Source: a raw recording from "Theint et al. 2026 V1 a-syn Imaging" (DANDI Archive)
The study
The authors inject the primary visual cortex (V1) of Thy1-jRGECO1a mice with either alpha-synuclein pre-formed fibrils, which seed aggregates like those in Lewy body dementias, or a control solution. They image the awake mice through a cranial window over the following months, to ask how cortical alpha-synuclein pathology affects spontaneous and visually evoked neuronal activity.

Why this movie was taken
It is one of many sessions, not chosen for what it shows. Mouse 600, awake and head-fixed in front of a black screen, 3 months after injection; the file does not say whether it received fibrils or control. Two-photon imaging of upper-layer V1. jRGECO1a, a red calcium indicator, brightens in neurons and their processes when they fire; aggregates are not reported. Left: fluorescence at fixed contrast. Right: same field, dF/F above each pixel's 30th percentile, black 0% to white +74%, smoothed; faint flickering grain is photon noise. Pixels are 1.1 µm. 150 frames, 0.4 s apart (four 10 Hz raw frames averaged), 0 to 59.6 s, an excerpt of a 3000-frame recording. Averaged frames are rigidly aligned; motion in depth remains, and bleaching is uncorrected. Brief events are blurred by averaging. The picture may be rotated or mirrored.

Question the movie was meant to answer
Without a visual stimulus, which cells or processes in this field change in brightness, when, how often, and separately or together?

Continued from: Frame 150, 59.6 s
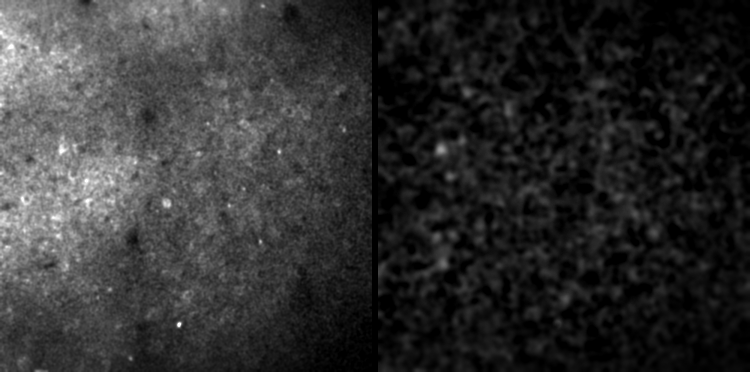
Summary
In upper-layer V1 of this awake mouse, spiking admits calcium and brightens jRGECO1a, while recurrent input and arousal can sustain activity without a stimulus. The excerpt opens with raised neuropil and a central neuron held high to 2.8 s; the neuropil settles by then, and the cell descends with a strong rebound at 5.6 s. From about 3 to 40 s firing is sparse: single cells and small groups rise for about half a second to a second, with lulls between. One scattered group, a right-hand neuron with cells below centre, above centre and at upper left, rises together at 20.0 and 30.0 s, and most of it again at 56.0 s.

From 40.4 to 46.0 s the network is more active, with broad neuropil rises at 40.4, 43.6 and 45.2 s. The central neuron fires at 41.2, 42.8 to 43.2 and 45.2 to 46.0 s. Broad rises follow at 47.6, 50.8, 52.8 and 58.4 s. Near-silent moments (14.0, 36.8, 46.8, 59.2 s) come on within a few tenths of a second. That is within the indicator's clearance in these mice (somatic half-decay 0.11 to 0.18 s, PMC6181368), and fixed puncta and outlines persist, so they probably reflect pauses in shared activity, with at most a small depth shift around 46 s.

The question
The movie answers largely. Many cell bodies brighten, mostly for about a second or less, a few for two seconds or longer. Several signal repeatedly: the central neuron in the opening seconds and at 41.2, 42.8, 45.2 and 48.8 s; the right-hand neuron at 20.0, 21.2, 28.0, 30.0 and 56.0 s; the far upper-left cell at 10.8, 23.6, 33.6, 37.6, 52.8 and 58.4 s. Most cells fire singly or in changing small groups, but not all groupings are random. The right-hand group recurs more often than independent timing would predict, though it was picked out after seeing the data, and the far upper-left cell rises with one above and left of centre at 10.8, 37.6 and 52.8 s. Neither set is fixed, since members also fire apart, and the central pair joined at 41.2 s separates at once. Neuropil changes together over most of the field; one possible single process appears at 32.4 s. Exact spike rates remain unresolved after averaging, and the file cannot link any of this to alpha-synuclein.

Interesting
First, the right-hand group spans about 240 µm yet reassembles three times in a minute, at 30.0 s with dark neuropil around its right-hand cells. Spontaneous ensembles that persist are known in layer 2/3 of mouse visual cortex (PMC8376248), so this may be one. I am moderately confident; testing all 3000 frames against time-shifted traces, then the same cells during gratings, would settle it.

Second, the central neuron is strongly raised at 0 to 2.8 s and in three bouts from 41.2 to 46.0 s, both times with raised neuropil, and otherwise mostly weak or silent after 10 s. It may follow a shared state such as arousal, or be unusually excitable. I am fairly sure it is the same cell. Pupil and running records, then targeted patch recording, would test this.

Third, a neuron left of and below the central one keeps bright resting fluorescence and looks filled rather than ring-like, yet rose only about 20% when its two neighbours rose strongly at 41.2 s. It could be quiet, express more indicator, carry trapped indicator, or have high resting calcium. The brightness is clear, the cause a guess. Its full trace, calcium lifetime imaging with a suitable indicator, and later histology could separate these.

